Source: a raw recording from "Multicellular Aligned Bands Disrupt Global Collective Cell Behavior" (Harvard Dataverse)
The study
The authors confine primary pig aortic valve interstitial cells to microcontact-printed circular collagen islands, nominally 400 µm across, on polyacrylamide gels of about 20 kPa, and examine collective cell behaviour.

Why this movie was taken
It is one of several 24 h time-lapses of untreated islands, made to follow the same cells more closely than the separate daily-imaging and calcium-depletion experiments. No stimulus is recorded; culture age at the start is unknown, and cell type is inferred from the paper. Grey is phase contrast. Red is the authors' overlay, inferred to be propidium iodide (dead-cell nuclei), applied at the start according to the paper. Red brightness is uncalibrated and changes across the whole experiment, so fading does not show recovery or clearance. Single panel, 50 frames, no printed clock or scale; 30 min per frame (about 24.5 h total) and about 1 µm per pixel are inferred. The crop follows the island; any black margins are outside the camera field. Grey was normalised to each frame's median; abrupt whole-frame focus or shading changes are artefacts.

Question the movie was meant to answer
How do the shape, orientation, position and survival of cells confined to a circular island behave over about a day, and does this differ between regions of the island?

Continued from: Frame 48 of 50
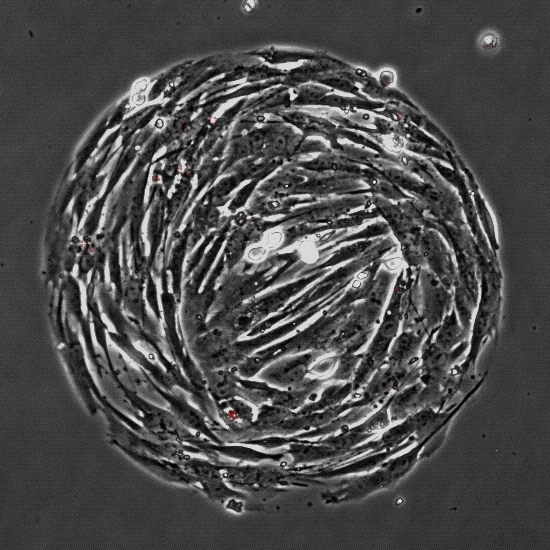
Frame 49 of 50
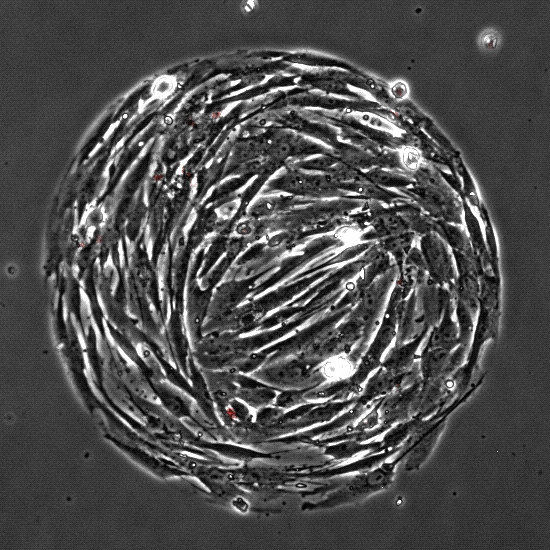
The dividing cells are rejoining the sheet within one 30 min interval while others round up. The left-of-centre daughters flatten among aligned neighbours, leaving one dull oval near where the right one sat. The lower-interior lens becomes a bright, slightly lobed body, as expected if it released more adhesions in mitosis. The bright sphere beside the former pair is replaced by a similar body nearly a tenth of the island's diameter farther along the same cell track. It may have slid, as the central pair might have earlier, or a different cell may have rounded.

The upper-left rim pair gives way to one ringed sphere a short way clockwise, which favours loosely attached cells over division. A blebby, rounded cell appears beside the left-rim dead nuclei; mitosis, early death or a landed floater could explain it.

Upper-left dead nuclei edge clockwise while the bottom one stays put, again local sliding. The swirl persists, with no clear new deaths.

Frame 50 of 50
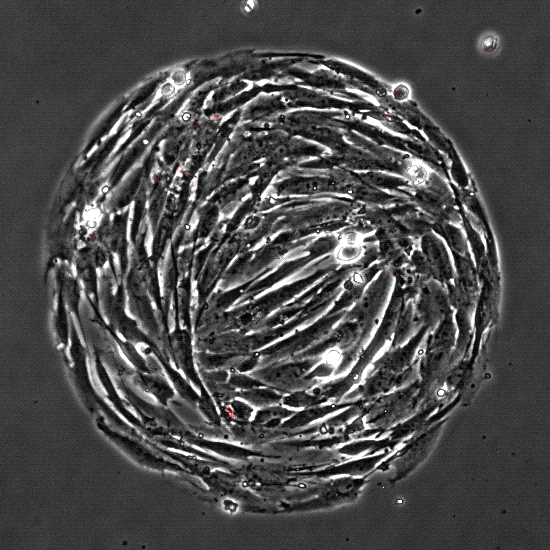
Cells keep rounding and dividing to the end of the movie, and not every division follows the swirl. The sphere on the cell track right of centre becomes a large ringed body with a smaller one stacked across its neighbours' axis. A misoriented division fits, but so does a large bleb or an overlapping loose cell. The lower-interior lobed body shrinks to one sphere beside a dark spread cell, perhaps one daughter respreading first.

The blebby left-rim cell compacts into a bright sphere, so mitosis or early death remains possible. The upper-left rim body is a pair again, which weakens my case against division there. At the upper right, a granular, blebby body without propidium iodide edges clockwise, apart from the stained round cell still perched on the border; it may be a dying or loose cell. At the lower right, the long projecting cell end withdraws, probably as adhesions fail under tension.

The bottom dead nucleus stays put while a right-side one edges counterclockwise. Over the day, rim alignment, still within about 10 degrees of the border, and the interior swirl outlast repeated division and local sliding. New propidium iodide appeared at the upper-right border late on, but in a body that may have settled from elsewhere; too few deaths are visible to compare survival between regions.

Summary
Valve interstitial cells fill the collagen island, grip it through integrins, and pull with actomyosin. Crawling, division and crowding continually disturb the sheet, yet its order lasts: rim cells follow the border while interior cells curve inward as a swirl.

By 3.5 h many interior cells looked narrower and more parallel. Dead nuclei slid back and forth in opposing directions, typically a few percent of the island's diameter. The sheet's texture agrees: the left and upper-left flanks crept clockwise, about 4 µm/h if a pixel is 1 µm, the lower right had almost no net drift, and the centre swung clockwise and back. Rounding and division were frequent from about 5 h to 10.5 h, with peaks of about nine rounded cells at 8 h and eight near 9.5 h. They ebbed from 11 to about 14 h, then continued in smaller bursts to 24.5 h. Daughters usually flattened within 30 to 60 min and realigned with their neighbours.

The rim opened and refilled notches from about 9 h, and the left-rim round cell probably detached by 17.5 h. The roughly ten dead sites seen at the start preceded filming. At 21 h two new propidium iodide spots appeared in a body that had lodged on the upper-right border at 17 h, so at least one late death is likely, though its origin is unknown.

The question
Partly. Orientation is answered best: cells in the outer tenth of the island lie within about 10 degrees of the border throughout, while those at the centre average about 40 degrees and form a parallel, curving band (frames 1, 19, 31, 43 and 50). Shape is partly answered. Interior cells start broader than rim cells and become slimmer (frames 1, 8 and 19), though cell shape was not measured and contrast changes. For position, both dead nuclei and sheet texture show uneven sliding, not rigid rotation; the outer two-thirds drifts clockwise by very roughly 15 to 20 degrees in a day while the centre has little net turn. One sibling island drifted the other way and another little, so no shared handedness appears. Rounding and division occur at the rim and inside (frames 15 and 17). Survival by region is not answered: deaths are few, mostly predate filming, and propidium iodide fades and returns across all islands checked.

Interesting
1. The swirl turns around two sharp bends on opposite sides of centre. They behave like the paired half-integer defects found when spindle-shaped cells fill a disc [PMC8767198]. The right-hand bend shifted counterclockwise by about 14% of the island's diameter, mostly in the first 10 h, while the lower-left one wandered and ended near its start. Defects can therefore move without destroying the pattern. Fairly sure; test by mapping orientation fields across islands and inhibiting myosin.

2. Some daughters respread along threads left by the mother (frames 21 to 24 and 45 to 48). Retraction fibres carry such a memory of the mother's shape in other cells [PMC7614879], so they may preserve order through division here. Yet two central daughters began crosswise and still realigned, so crowding may suffice. Moderately sure; image actin and chromosomes every few minutes, and cut the fibres by laser.

3. Division clustered at about 5 to 10.5 h. A sibling island also had most rounded cells at roughly 5 to 12 h, but another did not. Handling or a medium change before filming could have partly synchronised the cells, or clustering could be chance. Low confidence; compare more islands using a cell-cycle reporter and recorded feeding times.

